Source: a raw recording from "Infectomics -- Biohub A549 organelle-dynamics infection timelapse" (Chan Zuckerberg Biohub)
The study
An archive of live A549 human lung adenocarcinoma cells carrying fluorescent reporters, filmed in 3D on Mantis, a combined label-free and light-sheet microscope, to follow organelles with and without virus. With this marker there are 30 dengue fields and 6 uninfected fields.

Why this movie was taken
It is one field of the dengue condition (MOI 5), not chosen for what it shows. Left panel: fluorescence, green = SEC61B (endoplasmic reticulum), magenta = pAL40 (viral infection reporter). From general knowledge, not the record, such sensors are anchored in the endoplasmic reticulum and move into the nucleus once the viral protease cuts them. Right panel: label-free phase of the same field, one plane. 67 frames, 30 min apart, 3 to 36 h after infection (taking the archive's 'hours post perturbation' as the first frame); 0.227 µm per pixel. Fluorescence is a projection that may not span the full cell depth, shown at fixed contrast with gamma 0.7; the brightest parts can saturate. Bleaching, drift and focus are not corrected. Fields of one well can overlap, so they are not independent replicates.

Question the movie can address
Do the endoplasmic reticulum, the reporter's location and cell shape change over this period, and if so when and in which cells?

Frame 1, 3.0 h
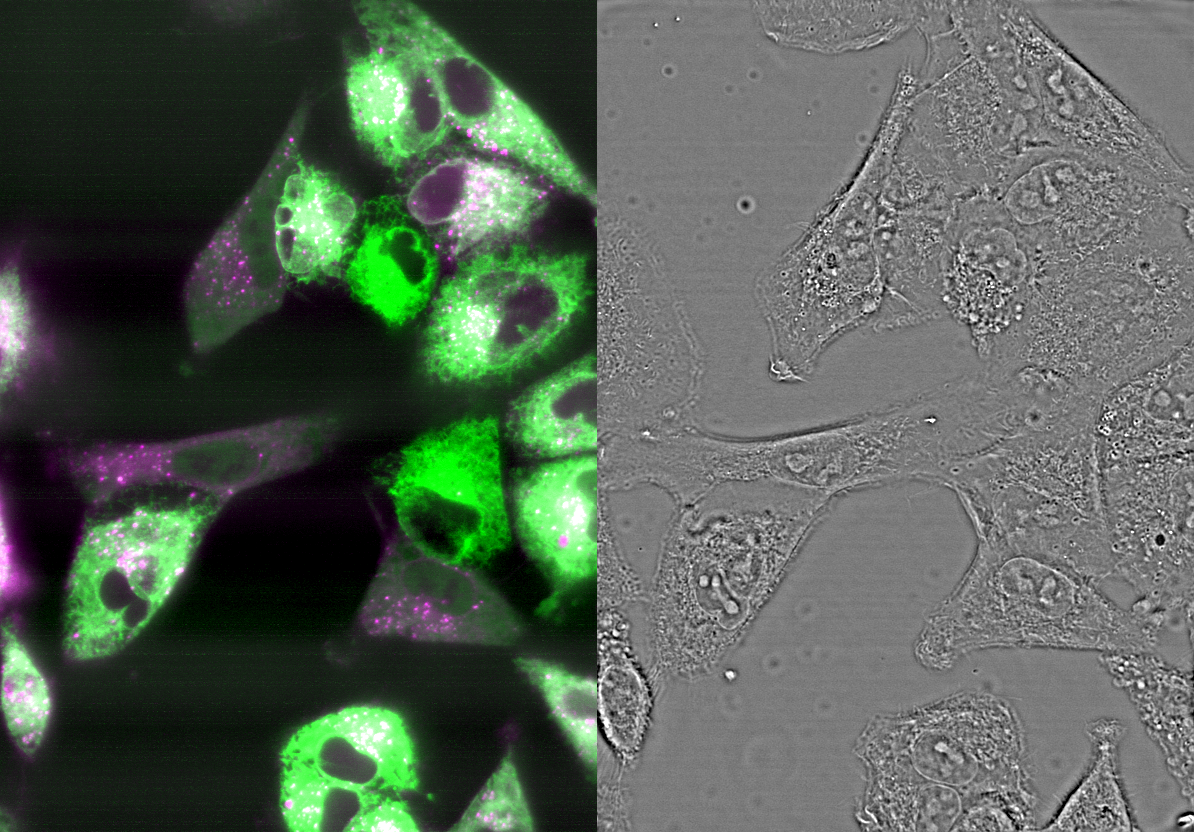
These A549 cells are lung epithelial cancer cells, and the organelle on view is their endoplasmic reticulum, marked by SEC61B, a subunit of the translocon through which new secretory and membrane proteins enter it. Dengue is known to depend on this organelle: its polyprotein is made and cut there, and its RNA is copied in remodelled ER membrane. The pAL40 reporter should stay in the cytoplasm, on ER membrane, until viral protease releases it to the nucleus, so the movie can test when each cell makes active protease and whether its ER and shape change with it.

At 3 h the cells look largely healthy, spread and attached, with clear nucleoli in phase. The ER is dense beside the nucleus and thins to a lacy network at the edge, but SEC61B level differs greatly between neighbours, probably from uneven expression. pAL40 is mainly cytoplasmic, with bright puncta that may be aggregates or lysosomal material. A few upper nuclei carry a faint pAL40 haze, which is a baseline to watch and not yet evidence of cleavage. One upper cell already has rounded, SEC61B-poor spaces, and its strongly labelled neighbour is packed with granules; this early, pre-existing stress or overexpression is as plausible as infection.

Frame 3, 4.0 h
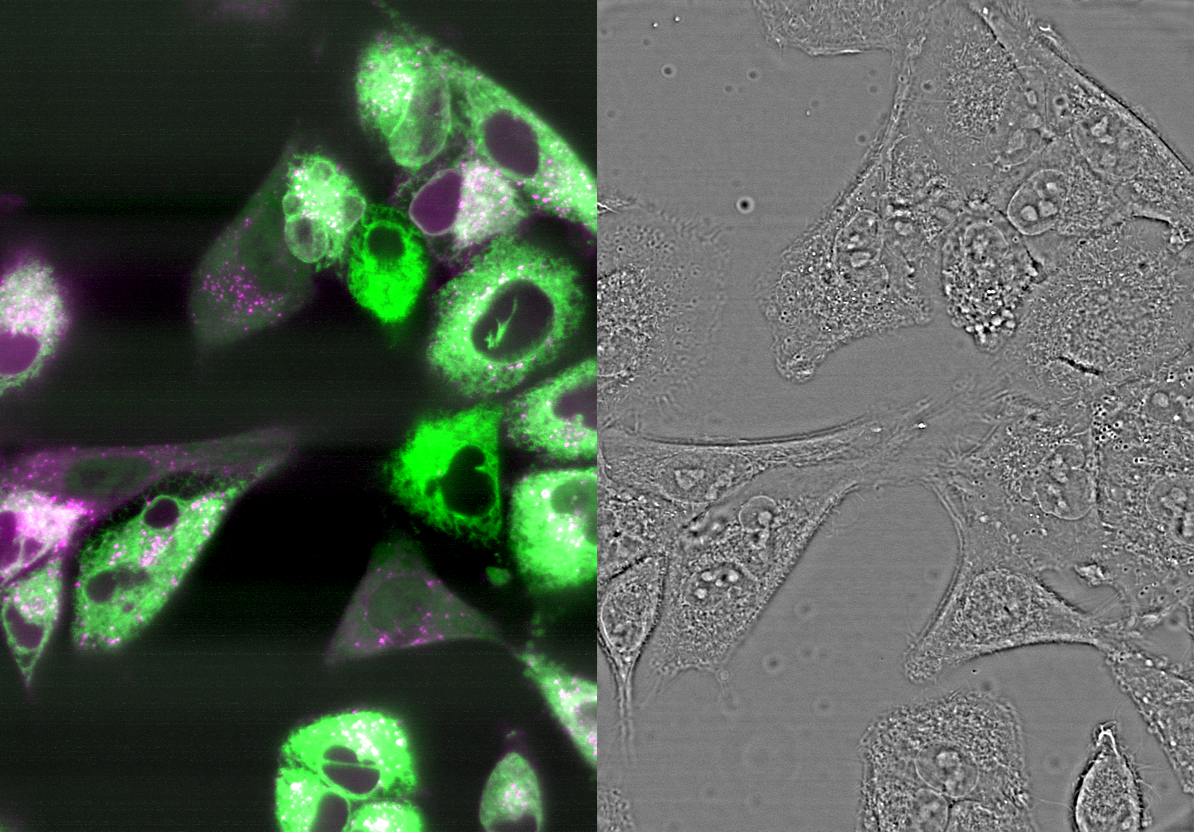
The cells are mostly crawling and reshaping, with no sign yet of protease release. The triangular cell redraws its edges and a strongly pAL40-positive cell moves in from the side, so ER and puncta shift with ordinary motility. Reporter still sits mainly in the cytoplasm. The faint nuclear haze persists in the same upper cells and also appears in the nucleus of a cell coming into view. At 4 h, when dengue translation is normally only starting, stable haze is better explained by baseline reporter, perhaps uncleaved leakage or out-of-focus light.

SEC61B also outlines the nuclear envelope, which is irregular here. In the elongated cell beside the spindle-shaped one, a round, SEC61B-rimmed body appears near its upper edge by 3.5 h and persists; nucleolus-like material in phase suggests a nuclear lobe or small nucleus. SEC61B strands crossing one large right-hand nucleus are probably envelope folds. The spaces I earlier linked to stress may therefore be nuclear lobes rather than vacuoles. The granular cell remains attached, its granules regrouping at one end.

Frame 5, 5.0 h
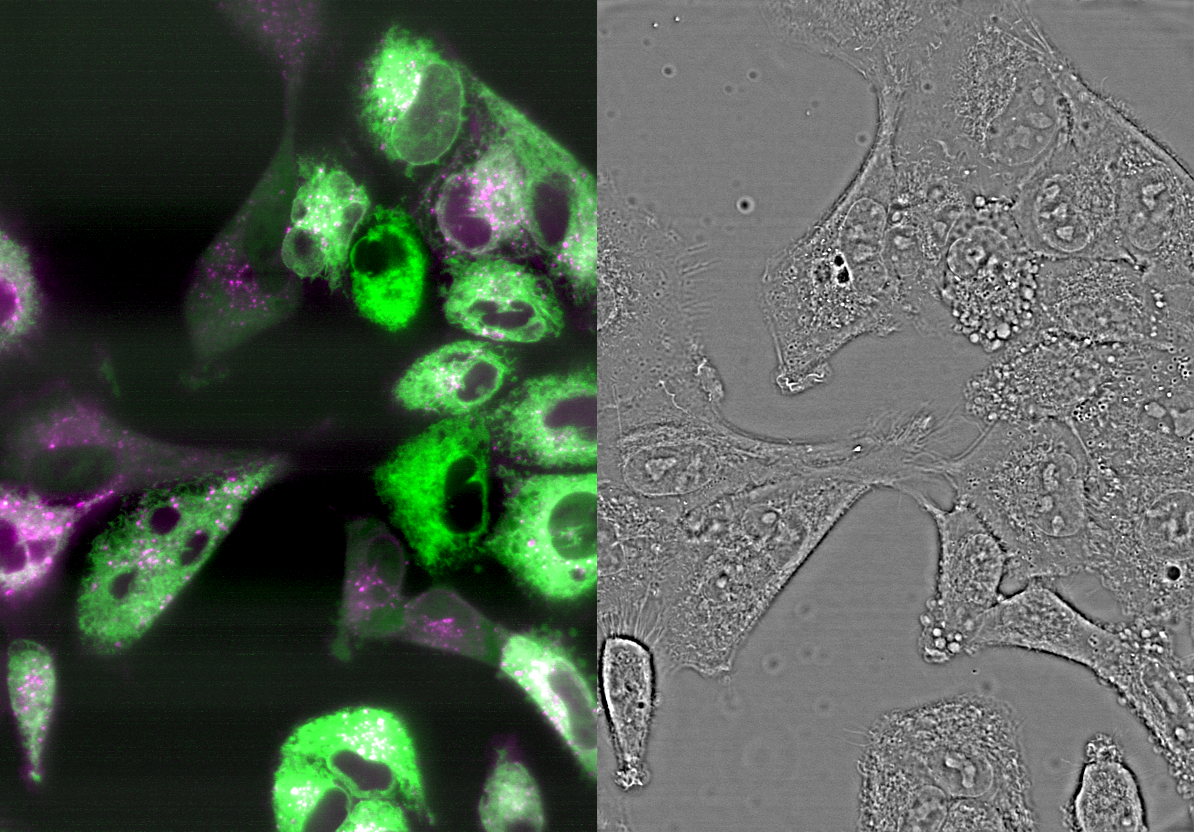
Two cells divide in this interval, so the main ER change so far comes from the cell cycle rather than from visible virus activity. The large right-hand cell rounds up by 4.5 h, its ER pushed to the periphery around an irregular SEC61B-poor centre where the chromosomes probably lie. By 5 h two smaller, respreading daughters replace it, each with a lobed nucleus outlined by SEC61B. The strands I called envelope folds at 4 h were therefore probably prophase infoldings, just before envelope breakdown. A neighbour below now shows similar strands and may divide next.

The triangular cell likewise rounds, then gives two daughters, each inheriting pAL40 puncta. Neither pair shows clear nuclear reporter accumulation. Because mitosis mixes nuclear and cytoplasmic contents, brief haze in new daughters would be weak evidence of cleavage.

The upper haze-bearing nucleus becomes lobed and partly overlain by ER, without convincing enrichment. The granular cell stays attached but carries larger round bodies, possibly blebs or vacuoles, suggesting stress of uncertain cause.

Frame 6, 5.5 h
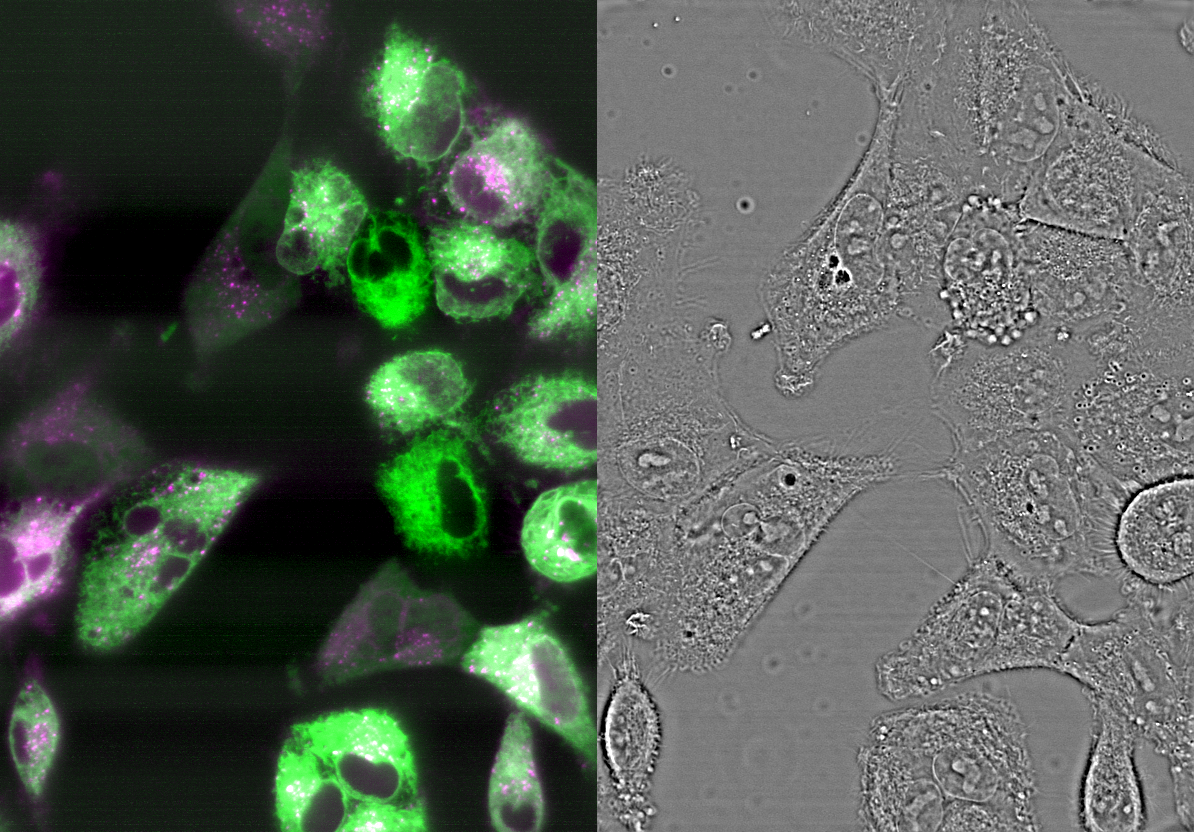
A third cell enters mitosis: the right-hand neighbour that had SEC61B strands across its nucleus at 5 h has now rounded into a smooth sphere, still anchored by fine retraction fibres in phase. Its lacy ER has become curved, layered sheets around an irregular SEC61B-poor centre, probably the spindle and chromosome region, with pAL40 puncta clustered beside it. This supports reading those strands as prophase infoldings, and shows cells still cycling at this stage.

The earlier daughters are settling into interphase. The pair with strong SEC61B spread apart; one nucleus is now broad and veiled by ER, probably re-expanding. The triangular cell's daughters flatten side by side, their nuclei outlined but not filled by pAL40. Haze in the upper nucleus persists without a clear rise, so protease release remains unsupported.

In the granular cell, SEC61B-lined partitions now divide the dark space. Phase shows a nucleus with nucleolus-like bodies there, so nuclear lobes are likelier than vacuoles, while peripheral granules still suggest stress.

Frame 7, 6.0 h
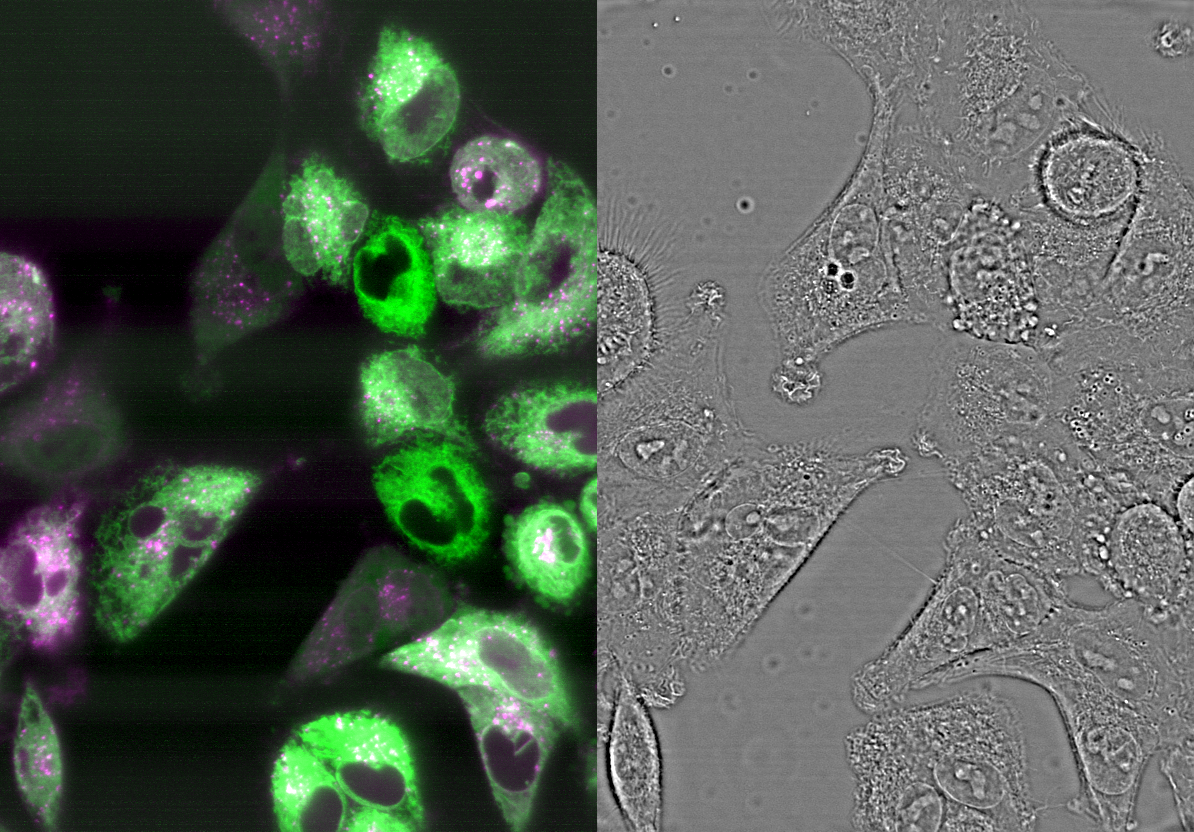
Cell division still dominates this interval. Two more pAL40-bearing cells, one in the upper cluster and one at the left edge, have rounded into spheres held by retraction fibres. SEC61B now spreads through both without their former clear nuclear outlines, so nuclear envelope breakdown is likely. Any nuclear reporter signal in these cells is uninformative until their envelopes re-form.

The cell that rounded at 5.5 h is smaller and fringed with SEC61B-containing blebs, with a second rounded body beside it at the field edge. That fits division, when cortical blebbing is common, better than death, but a partner cut off by the edge leaves this provisional.

Below, the spindle-shaped cell flattens and its cleft nucleus stays dark for pAL40. In the triangular cell's daughters, puncta cluster near one nucleus, probably vesicles gathering as interphase organisation returns, not diffuse nuclear release.

The strongly SEC61B-positive central cell's nucleus changes from oval to horseshoe-shaped around an ER-filled indentation; the cause is unclear. The granular cell persists, its SEC61B partitions mostly gone from view.

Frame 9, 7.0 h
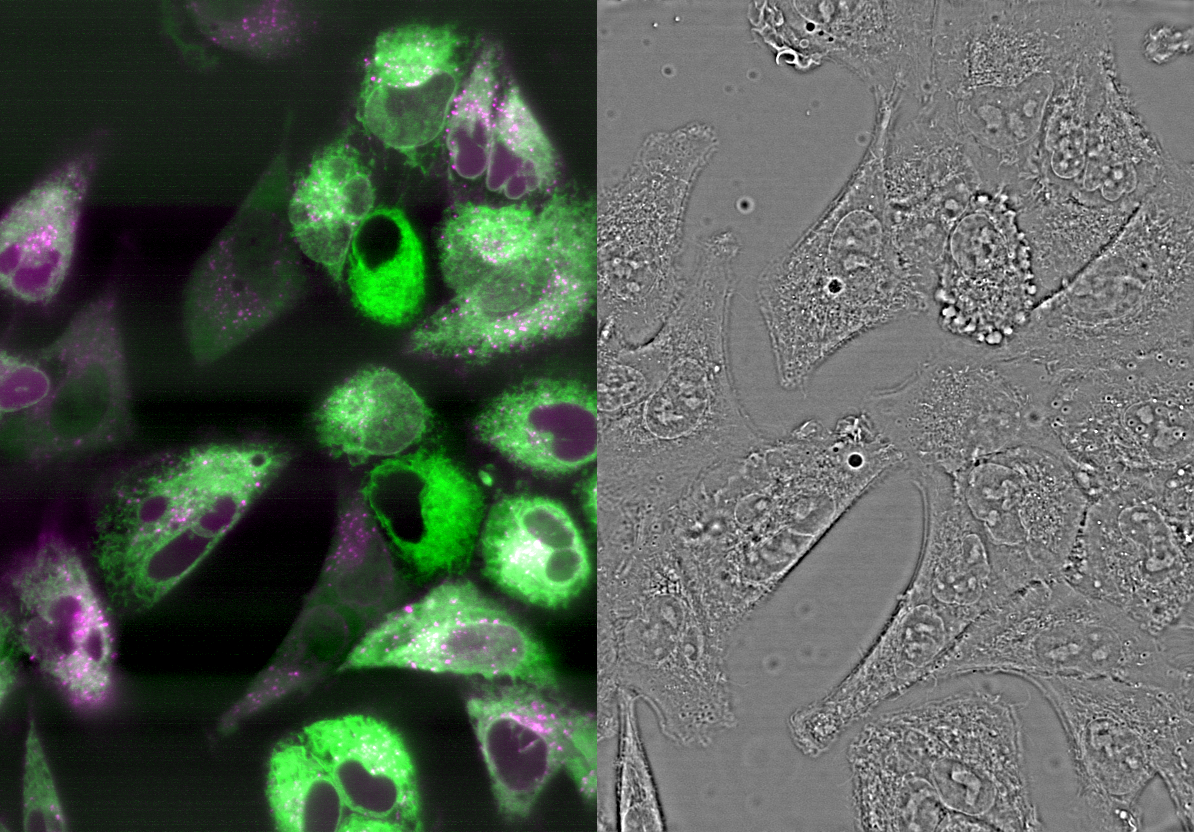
Both cells that had rounded by 6 h complete division, so mitosis remains the main cause of ER rearrangement. In the upper cluster and at the left edge, two daughters are already present by 6.5 h. By 7 h they have flattened, and SEC61B again outlines their nuclei, which are lobed in at least three. Their nuclei now hold diffuse pAL40, most evenly in the lower left daughter. That is the clearest nuclear signal so far, but soluble reporter trapped or imported as envelopes re-formed explains it as well as protease cleavage. Persistence or a rise hours later, or the same gain in a non-dividing cell, would favour cleavage.

The blebbing right-hand cell has respread with smooth edges and a two-part nucleus, which argues against death. The central cell's horseshoe nucleus is oval again, so that indentation was reversible. In the elongated multilobed cell, an ER-excluding, phase-dark body moves to the tip, perhaps a vacuole or droplet. The granular cell persists, still fringed with round bodies.

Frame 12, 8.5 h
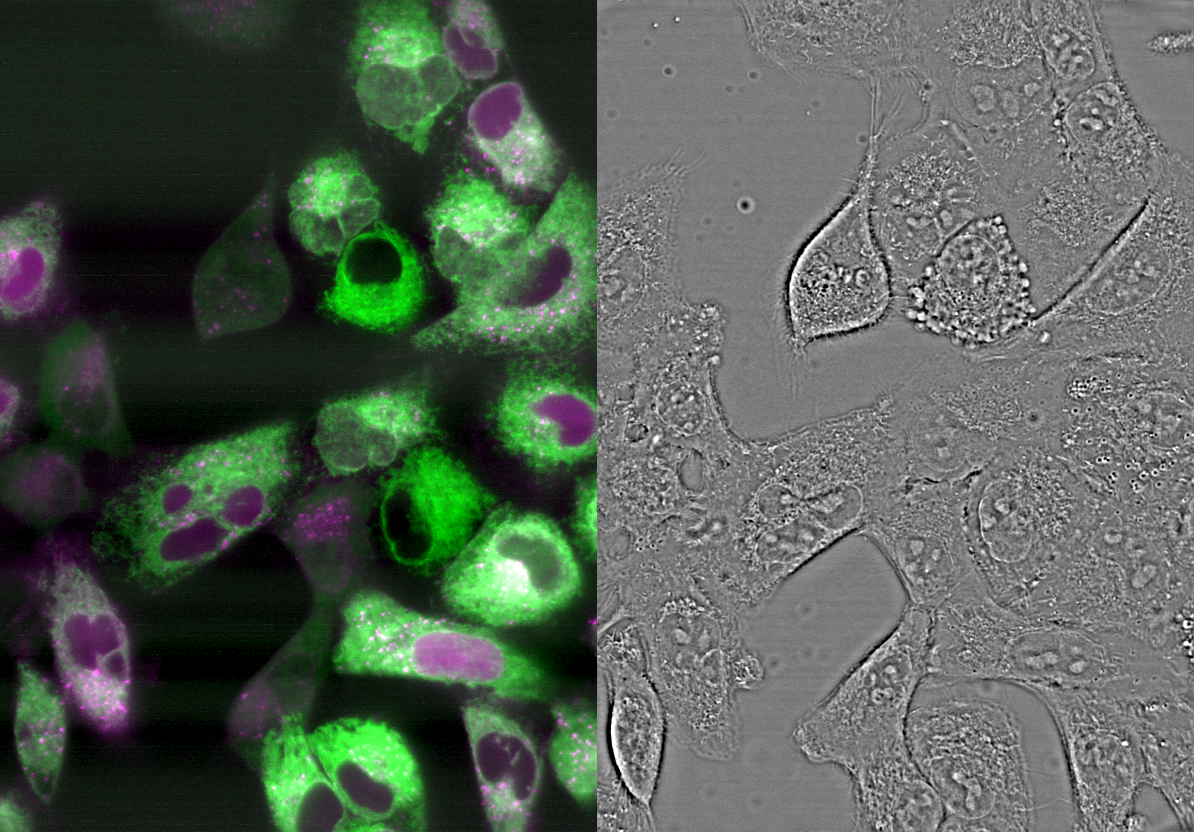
The first convincing nuclear rise of pAL40 begins in two attached cells that do not round here. The strongly SEC61B-positive cell just above the ER-rich binucleate-looking cell fills its nucleus at each step from 7 h, as it flattens into a broader shape, and the cell at the right edge, above the C-shaped nucleus, roughly doubles its nuclear signal. In both, cytoplasmic pAL40 does not rise with it. This fits viral protease releasing reporter, though changed import or focus remains possible; a similar ER-anchored dengue reporter began entering nuclei at about 8 h in U2OS cells (PMC9640912). The recent daughters in the upper cluster and at the left edge keep or gain nuclear signal as their nuclei round up, but mitotic mixing still clouds that reading. The two cells brightest in SEC61B show no pAL40 in nucleus or cytoplasm, so they cannot report protease at all.

ER change is still mostly cell-cycle and shape-driven. A faint left-edge cell rounds at 8 h and becomes two daughters by 8.5 h. The faint upper cell contracts, perhaps entering mitosis. The right-hand two-part nucleus becomes C-shaped around dense ER. The granular cell briefly extends a large bleb, then withdraws it, so it remains alive.

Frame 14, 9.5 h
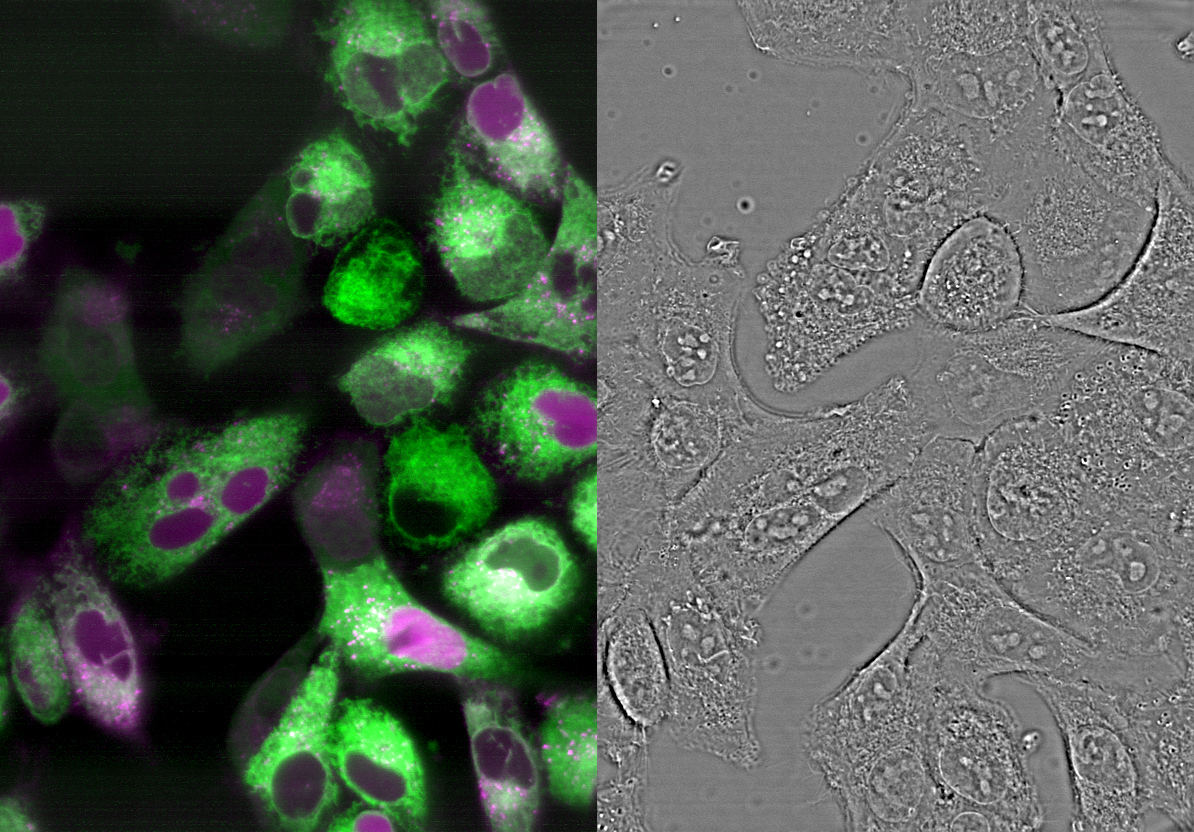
The granular, strongly SEC61B-positive cell probably enters mitosis. After keeping its fringe of round bodies and clear nuclear space through 9 h, it becomes a smooth-edged, rounded cell by 9.5 h, and SEC61B strands now fill the former nuclear area. Envelope breakdown would explain this, although ER lying over the nucleus could look similar. Either way, the lost fringe suggests reversible surface blebs, which weakens my earlier stress reading.

The faint teardrop cell is replaced by a rounded body and a flatter one at 9 h, then by a broad, spread area with two nucleus-like regions in phase. Division is likely, but a neighbour crawling in is possible.

Nuclear pAL40 keeps rising in the cell that filled first and in the attached right-edge cell, so transient leakage is less likely, though protease cleavage is still unproven. The first cell's nucleus develops a crease as it extends toward its faint neighbour, probably from mechanical reshaping. The central SEC61B-bright cell again has no pAL40 anywhere, so its dark nucleus means absent reporter and says nothing about infection.

